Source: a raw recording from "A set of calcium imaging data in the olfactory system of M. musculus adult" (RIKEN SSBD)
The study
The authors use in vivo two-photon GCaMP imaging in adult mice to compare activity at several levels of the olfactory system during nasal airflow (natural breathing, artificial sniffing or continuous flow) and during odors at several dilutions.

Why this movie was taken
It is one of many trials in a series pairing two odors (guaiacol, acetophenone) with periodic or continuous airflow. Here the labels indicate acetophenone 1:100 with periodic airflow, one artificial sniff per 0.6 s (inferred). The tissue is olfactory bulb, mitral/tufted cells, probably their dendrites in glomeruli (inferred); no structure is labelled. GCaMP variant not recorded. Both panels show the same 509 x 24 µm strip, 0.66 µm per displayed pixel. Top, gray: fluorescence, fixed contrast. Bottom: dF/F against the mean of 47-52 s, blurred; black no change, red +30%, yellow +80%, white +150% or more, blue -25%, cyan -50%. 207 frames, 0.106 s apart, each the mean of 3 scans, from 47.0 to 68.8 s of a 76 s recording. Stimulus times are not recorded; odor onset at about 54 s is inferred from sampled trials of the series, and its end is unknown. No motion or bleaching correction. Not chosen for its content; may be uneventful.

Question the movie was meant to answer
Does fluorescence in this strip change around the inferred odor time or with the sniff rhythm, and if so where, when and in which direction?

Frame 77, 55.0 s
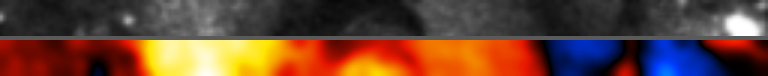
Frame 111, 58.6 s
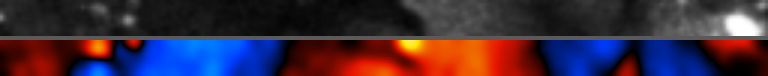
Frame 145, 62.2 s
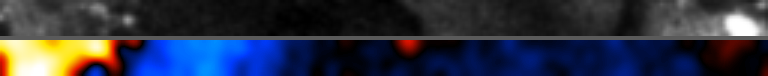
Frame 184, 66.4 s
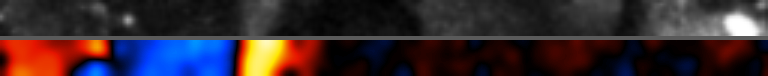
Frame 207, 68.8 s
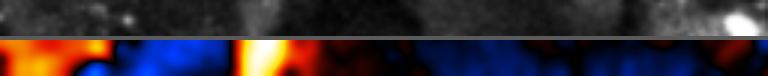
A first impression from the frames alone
The strongest first responder goes silent during odor, then its border strip reawakens sniff by sniff ahead of the rest. Seen: the whole territory ignites together near 54.5 s, collapses through its mean near 56.1 s and stays silent while neighbours keep bursting. The strip, roughly 30 µm wide, begins pulsing from about 62.8 s and reaches about +130-140% by 68.8 s. Behind a sharp edge, the rest stays about 25-35% below its mean until a weak rhythm returns after about 68 s. Known: sensory neurons can adapt or enter depolarization block, and the most sensitive output glomeruli can lose response at high concentration. Inference: as odor thins, the two parts cross back into their working range at different concentrations, so response after odor would read out a falling concentration in reverse order of block. The two parts switched on together but recover separately, so recovery reveals a boundary that onset hid.

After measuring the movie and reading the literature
Silenced smell units reawaken in order after odor
In one imaged field of a mouse's smell center, in 3 of 3 trials with a strong odor, a patch that fired hard at odor onset went silent within two seconds while a neighboring strip, also silenced in the two trials with sniff-like airflow, became active again first, seconds after the odor ended.

The cause is untested: there is no dilution series, no signal from the sensory terminals and no stimulus trace. One result also goes against a simple falling-concentration account: under continuous flow the core does not recover sooner.

What is seen. In the main movie a broad core and a 30 µm strip beside it brighten together at 54.5 s, drop below baseline at 56.1-56.2 s and stay nearly flat while neighbours pulse with every sniff. The odor appears to end near 60.5 s, when territory C stops. By one criterion applied to both, the strip's pulses exceed their own pre-odor range at 63.9 s and the core's at 68.0 s; movie 60 gives the same two times. The strip's pulses reach nearly eight times their pre-odor size.

Counts. Core silenced, 3 of 3 acetophenone trials. Strip silenced during odor, 2 of 3: under continuous flow it fades but keeps pulsing. Strip active before the core afterwards, 3 of 3. Core rhythm returns in 2 of 3, and its mean regains baseline in 0 of 3 before the excerpt ends. Guaiacol at another dilution shows none of this, 0 of 3. All seem to be one field, so these are trials, not animals.

Could processing make it? Averaging three scans hides order below 0.1 s, but not seconds of silence. Landmarks are stable, nothing clips, both panels and all image thirds agree.

What changes in the reader's account. The border is visible before odor in pixel correlations and in guaiacol responses, so two adjacent glomeruli are likelier than one divided unit (inference).

Explanation. I favour, at about one in two, loss of sensory drive at excessive concentration with return as odor clears. In the one continuous-flow acetophenone trial the strip rises and then falls in clean air without rhythm, as a unit swept through its range should. In two periodic trials it returns about 2 s later, and the left territory keeps responding as if odor lingered. Against it: the core stays low under continuous flow, the strip-core delay is fixed at 4.1 s in both periodic trials, and units that were never silenced also dip after odor (C after acetophenone, left after guaiacol). Inhibition from the visible neighbours explains the core poorly, since they stop while it stays silent, but slow or unseen inhibition survives.

Literature. The nearest opened paper, PMC8059884, shows adapting glutamate input at high concentration in sensitive glomeruli. What remains is the ordered, airflow-dependent return after odor. The source paper was not accessible and may plot it.

Decisive test: image sensory terminals in both units across acetophenone dilutions. Recovery delay growing with concentration, core always later, would support it; terminals bursting while output is silent would point to inhibition.

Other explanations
1. Inhibition within the bulb, about 0.27 (untested). For: nearly half of output glomeruli are non-monotonic with concentration, more so the sensitive ones (PMC11908152); below-baseline fluorescence; several territories (D, E) fall during odor (D -0.25 to -0.32 on gray, 3 of 3). In periodic trials left activity and strip silence overlap after odor. Against: in movie 58 left and C stop by about 61 s but the core stays low; and the strip pulses longest there, although left is larger. Long-lasting or out-of-view inhibition is not excluded.
2. Unit-specific adaptation and recovery times without a concentration readout, about 0.15. For: the strip-core delay is the same (4.1 s) in both periodic trials, and the core does not hurry under continuous flow. Against: the strip return time changes with airflow and overshoots to several times its pre-odor rhythm.
3. Post-inhibitory rebound or an offset response in the strip, about 0.06. For: tonic hump after offset in movie 58. Against: growth over more than 5 s, sniff by sniff, in 2 of 2 periodic trials.
4. Motion, focus, bleaching, averaging or display, about 0.02. Against: stable landmarks, all image thirds agree, both panels agree, core F0 normal in the guaiacol files.

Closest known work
Nearest opened: PMC8059884 (passages). Same: high concentration turns sustained sniff-linked input into strongly adapting input, most in sensitive glomeruli, mirrored in mitral/tufted calcium. Left as new: near-complete silence followed by a post-odor return in a fixed order in two adjacent units, with timing that changes with airflow; I did not see this in the passages read.
PMC11908152 (passages): non-monotonic output glomeruli, acetophenone included; attributed to inhibition and said not to be rapid adaptation. Differs: measured during odor.
PMC8474650 (passages): bulb contribution to adaptation across pulses; recovery time left open.
PMC4585128 (abstract opening only): habituation from reduced peripheral input after 30 s odor.
PMC5890244, PMC9352350 (passages): no matching post-odor result seen. PMC3761593 (odor afterimage) could not be opened and could be closer.

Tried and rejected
Motion, clipping, duplicated frames: rejected. Local drift in one edge of the strip image: rejected, all thirds agree in 3 of 3. Display scaling: gray and colour panels give the same return times. Bleaching or damage: not supported, assuming file order is run order. Boundary revealed only by recovery: rejected. Spill-over from x 290-320 as the whole source of the strip's guaiacol response: unlikely, since the strip has its own plateau at x 248-272, though some spill is possible. Core before strip at onset: not resolvable. Sniff-phase shift of the returning strip: all territories shift after about 60.7 s, no claim. x 288-318 as a separate recovering unit: could be spread from the strip, no claim.
Withdrawn from my first draft: that movie 58 repeats the silencing of both units; only the core is silenced there.

